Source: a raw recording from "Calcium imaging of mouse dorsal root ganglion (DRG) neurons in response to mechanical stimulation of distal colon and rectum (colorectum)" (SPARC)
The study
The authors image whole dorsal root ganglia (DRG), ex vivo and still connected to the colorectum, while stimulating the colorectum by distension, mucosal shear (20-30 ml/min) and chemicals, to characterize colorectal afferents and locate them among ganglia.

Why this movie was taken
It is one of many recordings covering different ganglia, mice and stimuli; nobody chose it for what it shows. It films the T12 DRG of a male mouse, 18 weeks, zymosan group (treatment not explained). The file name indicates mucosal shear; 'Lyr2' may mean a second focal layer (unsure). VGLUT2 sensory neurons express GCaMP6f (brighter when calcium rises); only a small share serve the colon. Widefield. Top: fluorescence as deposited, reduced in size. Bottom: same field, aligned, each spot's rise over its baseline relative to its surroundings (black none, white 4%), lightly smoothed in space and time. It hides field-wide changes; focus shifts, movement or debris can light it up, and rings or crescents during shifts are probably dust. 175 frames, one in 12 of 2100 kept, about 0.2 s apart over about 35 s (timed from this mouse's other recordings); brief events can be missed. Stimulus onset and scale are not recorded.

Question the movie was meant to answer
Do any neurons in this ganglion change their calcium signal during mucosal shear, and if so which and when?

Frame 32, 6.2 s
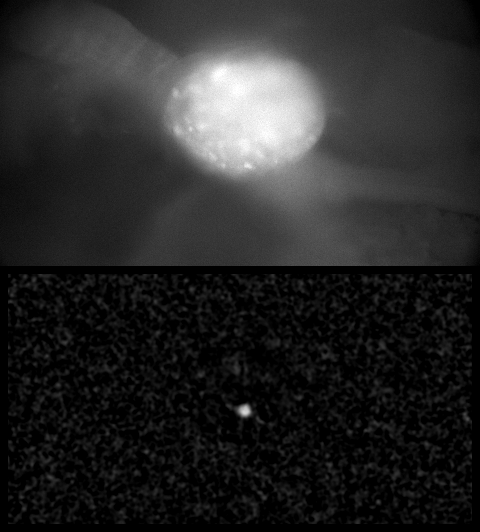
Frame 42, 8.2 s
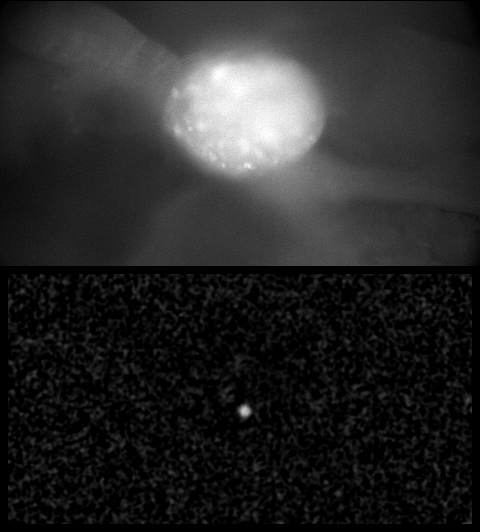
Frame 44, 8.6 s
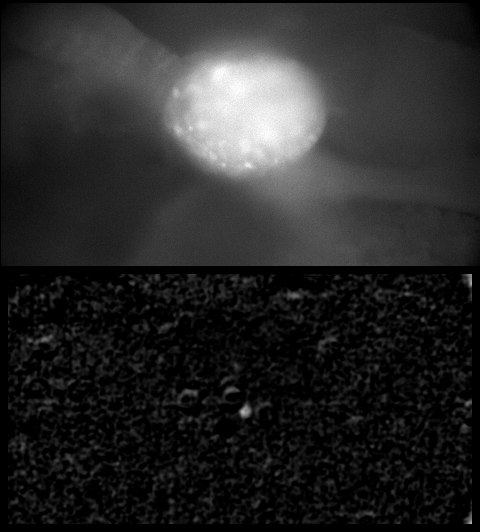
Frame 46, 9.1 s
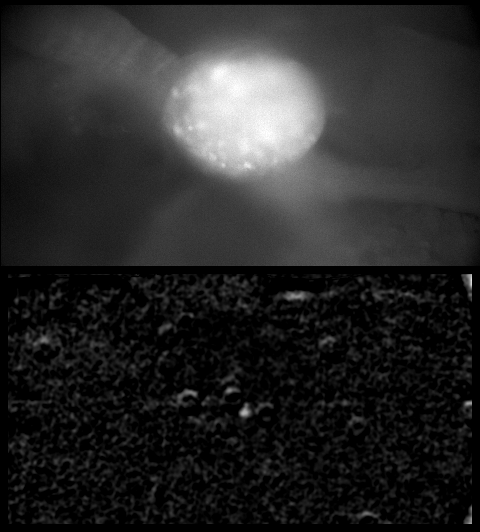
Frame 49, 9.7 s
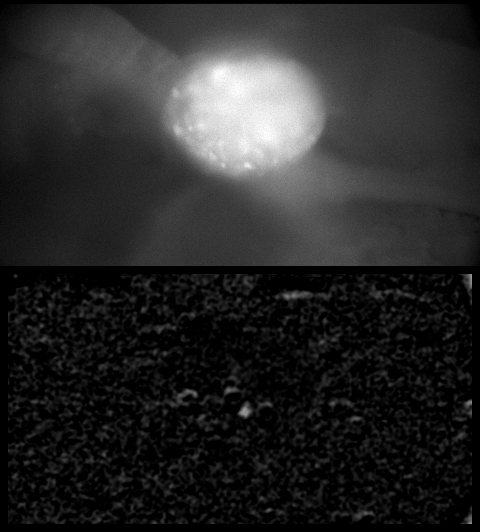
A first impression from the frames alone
One neuron's firing bouts grow from sub-second blips to an 11 s discharge. Frames: the same compact soma brightens weakly near 2.8 and 4.4 s, probably at 12.5 s, more strongly from 14.9 to about 17 s, then stays near the top of the 4% scale from about 21.7 to 31 s. It drops near 32.7 s and partly refills near 34 s. Knowledge: somatic GCaMP6f in DRG neurons usually clears in 1 to 2 s, so a plateau this long implies repeated spikes or impaired clearance. Inference: the escalation could reflect a stimulus that strengthens or reaches the ending progressively, sensitisation of an afferent in a zymosan-group mouse, or an intrinsic burster drifting toward tonic firing. A brief burst to stroking, the usual mucosal afferent response, does not match.

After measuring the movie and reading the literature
A sensory neuron's calcium bursts end in a plateau
One small nerve cell in a mouse ganglion flickers and then stays bright for the last 15 seconds of a recording, but it was active before the tissue moved, it is weak evidence for steadily growing bursts, and none of three other repeatedly bursting cells that were checked shows such growth.

Whether flow caused anything here cannot be tested: valve times, a no-flow recording, full-rate frames and a repeat at this focus are missing. What can be tested is one cell in one movie.

A small soma near the lower edge of the ganglion changes its calcium signal throughout. Position and width are constant across bouts, 35 other bright spots do not follow it, and the trace is the same without registration (r=0.99) [14,18,32]. The signal belongs to the cell, or to one exactly in line with it.

The growth story is weaker. The lower panel clips signal below its baseline, which turned early bouts into blips. In the fluorescence panel the first bout lasts 1.2-5.0 s at 4.3%; then weaker, shorter ones follow, one at 12.3 s, a 3 s bout from 14.7 s, a return to floor, and an abrupt rise at 20 s to 9.3% that lasts with one partial dip to the end of the file [15,18]. A rank test on bout peaks gives rho 0.60-0.77, with p from 0.024 to 0.17 depending on threshold; without the last bout nothing remains (p=0.21) [32]. Growth is neither established nor excluded.

Other cells do not support growth as a pattern. Of three repeatedly bursting cells in other movies, one shrinks, one is level and one has no order [29,32]. They were chosen after a survey. Two further cells show long epochs, one in this movie and one, fluctuating, in a saline-group ganglion [29]. Zymosan sensitisation is therefore not needed, though no matched control exists.

Timing is mixed. The cell was active 7 s before the tissue first shifted at about 8.2 s [10,18], which favours ongoing activity. But weak and stronger bouts begin near tissue movements at 8.9 and 14.7 s, the plateau arises during a slow opposite drift, and the trace correlates -0.56 with the motion marker [32]. I therefore keep about 27% for a shear- or motion-driven response. The cell is quiet during distension at the same focus [14], which fits either a mucosal afferent or an occasional firer outside the colon pathway.

The plateau itself is probably repeated firing: earlier decays are fast, 1.1-1.2 s [15]. Its ripple, barely above background, implies in a linear model regular firing of about 3 Hz or more, unless the indicator saturates [18]. Spikes were not recorded.

The nearest paper opened, PMC7991386, reports summation above 0.5 Hz and shear responses usually below 2 Hz [11]; spontaneous DRG transients are known from PMC11017743 [19]. New is only this single case. I judge it a known kind of activity, about 58% ongoing irregular bouts ending in summation.

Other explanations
1. Shear- or motion-driven afferent with maintained drive (about 27%). For: shear movie; quiet during distension at the same focus, the paper's mucosal class [11,14]; bouts at 8.9 and 14.7 s near tissue shifts and the plateau during slow drift [32]. Against: four-second bout before any tissue shift [18]; the drift is smooth at 20 s when the signal jumps 5.6% in 0.4 s [15,32]; the paper puts shear-evoked spikes usually below 2 Hz [11].
2. Intrinsic burster turning tonic, or a calcium plateau/slow clearance without continuing spikes (about 9%). For: smooth plateau, 4 s final decline, borderline growth. Against: fast decays before it, dip and refill at 32-34 s [15].
3. Progressive sensitisation by zymosan (about 4%). Against: no stable trend, no growth in 3 of 3 other bursting cells [29,32]. No matched saline T12 shear movie, so essentially untested.
4. Focus, motion or dust artefact (about 2%). For: correlation -0.56 with motion marker. Against: fixed position and width, quiet neighbours, unregistered trace identical, bouts before motion [14,18,32].

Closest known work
Nearest: PMC7991386 (opened in part): same preparation and indicator; summation explains a plateau; reports low-rate shear responses. Left over: one cell with ongoing bouts and a 15 s plateau [11].
PMC6513768 (opened in part): lumbosacral version; transients return in 1-2 s, elevated level tracks fast firing; Figure 3C caption: typical shear response, not seen [16,20].
PMC11017743 (opened in part): spontaneous calcium transients in L4 DRG neurons in paw inflammation, blocked by lidocaine; in vivo and GCaMP6s [19].
PMC3791392 (opened in part): ongoing calcium discharge in mouse colon spinal afferent endings under maintained stretch; endings, not somata [30].
The other searches returned no title or opening about growing bouts to shear [12,13,17,23,24,26,27]; this is a limited search.

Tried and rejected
Dust or motion as source: rejected by footprint, neighbours and unregistered trace [14,18,32]. Display saturation: upper-panel pixels not clipped [6]. Focus drift: sharpness falls about 3% at 8.4 s; its timing does not match the bouts [6]. Spot (158,213), r=-0.73, was mostly ring contamination by the target; -0.33 remains after masking, unexplained [14,32]. Reading 12.3 s as one spike and the plateau as 1.5 Hz: rejected by missing ripple [18]. Tissue motion as a flow clock: marks movement only [10,32]. Survey spots on dust crescents were not used for durations [25,32]; the survey printout was cut before the last two movies, so I give no dataset-wide rate [32].
Data processing: 1 frame in 12 can miss or merge brief events, and bout counts (5-7) vary with threshold; the plateau, over 70 kept frames, cannot come from this. The lower panel's clipping did create the 'sub-second blips'. Widefield light from other depths dilutes amplitudes; a second cell exactly above or below is not excluded.

